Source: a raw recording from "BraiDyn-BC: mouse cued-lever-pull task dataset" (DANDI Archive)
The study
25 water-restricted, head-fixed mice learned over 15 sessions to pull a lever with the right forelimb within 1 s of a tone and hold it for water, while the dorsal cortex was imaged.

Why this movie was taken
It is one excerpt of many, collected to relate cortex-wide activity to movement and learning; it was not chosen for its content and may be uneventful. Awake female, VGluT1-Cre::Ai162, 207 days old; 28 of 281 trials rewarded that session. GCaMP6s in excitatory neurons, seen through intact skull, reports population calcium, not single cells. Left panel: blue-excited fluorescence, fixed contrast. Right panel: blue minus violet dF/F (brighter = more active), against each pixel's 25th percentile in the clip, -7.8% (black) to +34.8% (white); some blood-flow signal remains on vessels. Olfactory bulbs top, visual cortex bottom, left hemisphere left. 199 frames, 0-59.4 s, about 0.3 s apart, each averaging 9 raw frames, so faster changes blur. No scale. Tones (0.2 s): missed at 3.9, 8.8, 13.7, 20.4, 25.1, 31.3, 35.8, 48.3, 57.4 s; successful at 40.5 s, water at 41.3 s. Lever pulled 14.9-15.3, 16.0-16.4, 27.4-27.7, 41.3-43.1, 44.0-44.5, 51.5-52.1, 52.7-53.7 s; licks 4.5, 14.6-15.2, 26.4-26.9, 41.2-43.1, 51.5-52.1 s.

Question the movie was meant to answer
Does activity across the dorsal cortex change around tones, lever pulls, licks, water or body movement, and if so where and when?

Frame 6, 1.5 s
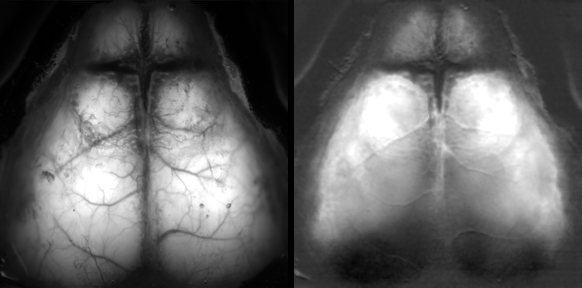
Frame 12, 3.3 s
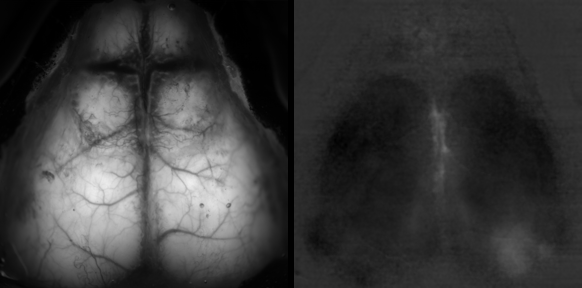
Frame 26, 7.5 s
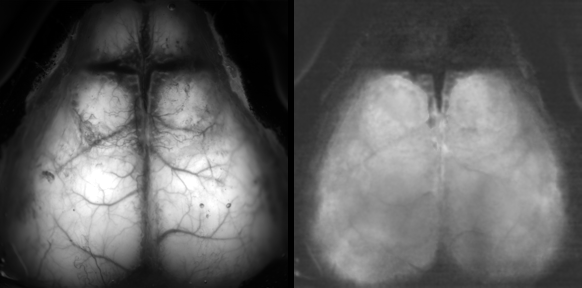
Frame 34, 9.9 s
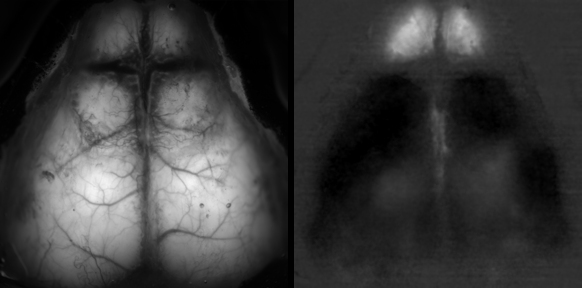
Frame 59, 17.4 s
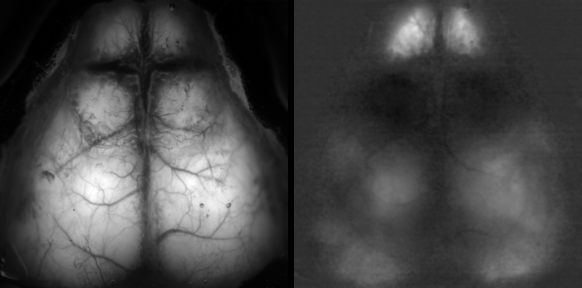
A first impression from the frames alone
Several large frontal bursts coincide with a tiny whole-image shift, possibly a brief twitch. Seen: relief-like sharpening of vessels, sutures and outer tissue edges appears at 1.5, 29.7, 46.5 and 58.2 s and is much weaker in neighbouring quiet frames. The notes give shifts of about 0.1-0.25 pixel and rightly say this cannot create the signal, but do not ask why it recurs at burst onset. Inference: these bursts may drive, or follow, a brief head, jaw or body jerk that a 2 s load average would dilute. That matters because spontaneous bursts with a small jerk would be less like purely covert slow waves and nearer to startle, a twitch or epileptiform discharge with motor output.

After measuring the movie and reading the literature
Image jolt at brain bursts is a software artefact
When the front of the mouse's cortex flashes brightly, the whole picture slides by up to about 0.3 pixel, most likely because the alignment software mistook the flash for movement, so the slide is not evidence of a twitch.

What could not be done comes first: the authors' unregistered frames, code, full-rate load signal and videos were unavailable, so the cause is inferred by simulation and a small real twitch is neither shown nor excluded.

The first reader saw the whole picture, bone edges included, take on a relief-like look at four frontal bursts, and suspected a twitch. The displacement is there at 4 of 4. Features outside the fluorescent cortex move down by 0.28, 0.20, 0.09 and 0.12 pixel, the brain moves with them, and there is hardly any sideways movement.

It is not evidence of a twitch. Fifty of 199 frames are displaced by at least 0.09 pixel; 22 of these have low frontal signal, and 15 move the other way, as at 40.2 s, when visual cortex is bright and frontal cortex dim. The shift follows the front-to-back balance of brightness (r=0.88).

The Methods suggest why. Displacement was estimated from the calcium-sensitive blue image by rigid NoRMCorre registration to the mean, and applied to both colours. If brightness can fool such a registration, a motionless brain should seem to move. I multiplied one static image by each frame's smoothed brightness, after undoing the measured shift, and registered the result. In 6 of 6 movies from four mice these motionless frames reproduce the measured vertical shift (r=0.88-0.98, slope 0.96-1.14); in this movie r=0.96, and the mean residual at the four bursts is -0.005 pixel. High-pass filtering the synthetic frames removes the effect (at most 0.004 pixel), and a genuine shift put through the procedure does not imitate it.

Some results were less tidy. An earlier predictor left 0.048 pixel unexplained at 1.5 s. Sideways shifts are not predicted consistently. Weak residual links with brightness balance remain in some movies (partial r up to 0.26). A test for 0.1-pixel steps was inconclusive.

Body movement, known only as two-second averages, is unrelated to the vertical shift in 6 of 6 movies, but is related to the tiny sideways shift in 5 of 6. Real movement thus seems to leave a different trace, and it is ordinary at the bursts. The likely order is burst, mistaken correction, shift.

The mechanism is known in fMRI, where brain activity biases motion estimates according to its spatial asymmetry (PMC12247554), and a calcium-imaging toolbox warns of the same confusion (PMC7244005). I found no wide-field GCaMP report in my searches. What remains is a practical caution for these clips: do not read sub-pixel vertical shifts as body movement, and preferably estimate registration from violet or high-passed frames (inference).

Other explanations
1) Twitch or jerk as the source of the shift: below 5%. For: timing at bursts, rigid, outside tissue. Against: size and sign follow from brightness alone; equal and opposite shifts without bursts; 2 s load is unrelated to max |dy| in 6 of 6 movies (rho -0.13 to 0.28, all p>0.13) and to the residual (all p>0.4). By contrast load relates to sideways shift in 5 of 6 movies (rho 0.47-0.67, p<0.01; resting movie p 0.18; uncorrected for several tests). So real movement probably leaves a small sideways trace, and at 4 of 4 bursts the sideways shift is ordinary. Load bins at the bursts: 0.6, 1.1, 0.5, 0.9; clip median 0.85. A real twitch could have been removed by the authors' correction, so stillness is not shown.
2) Scattered fluorescence altering brightness at edges: about 2%; both outer halves and brain vessels give one rigid shift.
3) Shift creating the burst: rejected by inference; sub-pixel shifts do not make broad dF/F of tens of percent.
4) Epileptiform discharge with motor output: the shift is no evidence. Whether the bursts are epileptiform was not tested.

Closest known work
PMC12247554 (opened in passages), the nearest: resting-state fMRI global activity biases y and z motion estimates, reflecting anterior-posterior and superior-inferior asymmetry; cites Freire & Mangin 2001 for task fMRI. Same: mechanism and dependence on asymmetry. Differs: fMRI, not wide-field GCaMP. 
PMC7244005 EZcalcium (opened in passages): says changes with element activity may be mistaken by simple static registration algorithms for translation; adopts NoRMCorre. Same: principle in calcium imaging. Differs: no wide-field measurement. 
PMC5604087 (opened in passages): large brief fronto-lateral bilateral events in GCaMP6 lines, no obvious behavioural manifestations other than very rare generalized seizures. Bears on the bursts, not the shift. 
PMC9518861 (abstract only): the converse, motion creating fluorescence artefacts. 
Left as new: only the size of the bias in these six processed clips, a technical caveat.

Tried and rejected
First prediction script failed on a library argument, rewritten in a check. Quantisation at 0.1 px: the comb test did not single out 0.1 px in the main movie (0.66 at 0.10, 0.70 at 0.11-0.12). Dwell levels beat phase-randomised surrogates in 6 of 6 movies but only marginally in the resting one (28 vs 27), with spacing 0.09-0.12 px; supporting at most. 
Data handling: measurements use the left panel, so the dF/F subtraction in the right panel did not create the shift. Averaging 9 frames dilutes brief shifts but cannot make one correlated with brightness. The excerpt forced me to use a clip mean, not the session mean, as template. 8-bit gamma coding and 0.13% saturated left-panel pixels passed the injected-shift test. 
Searches for this bias in wide-field imaging found no direct report; that is not proof of absence.

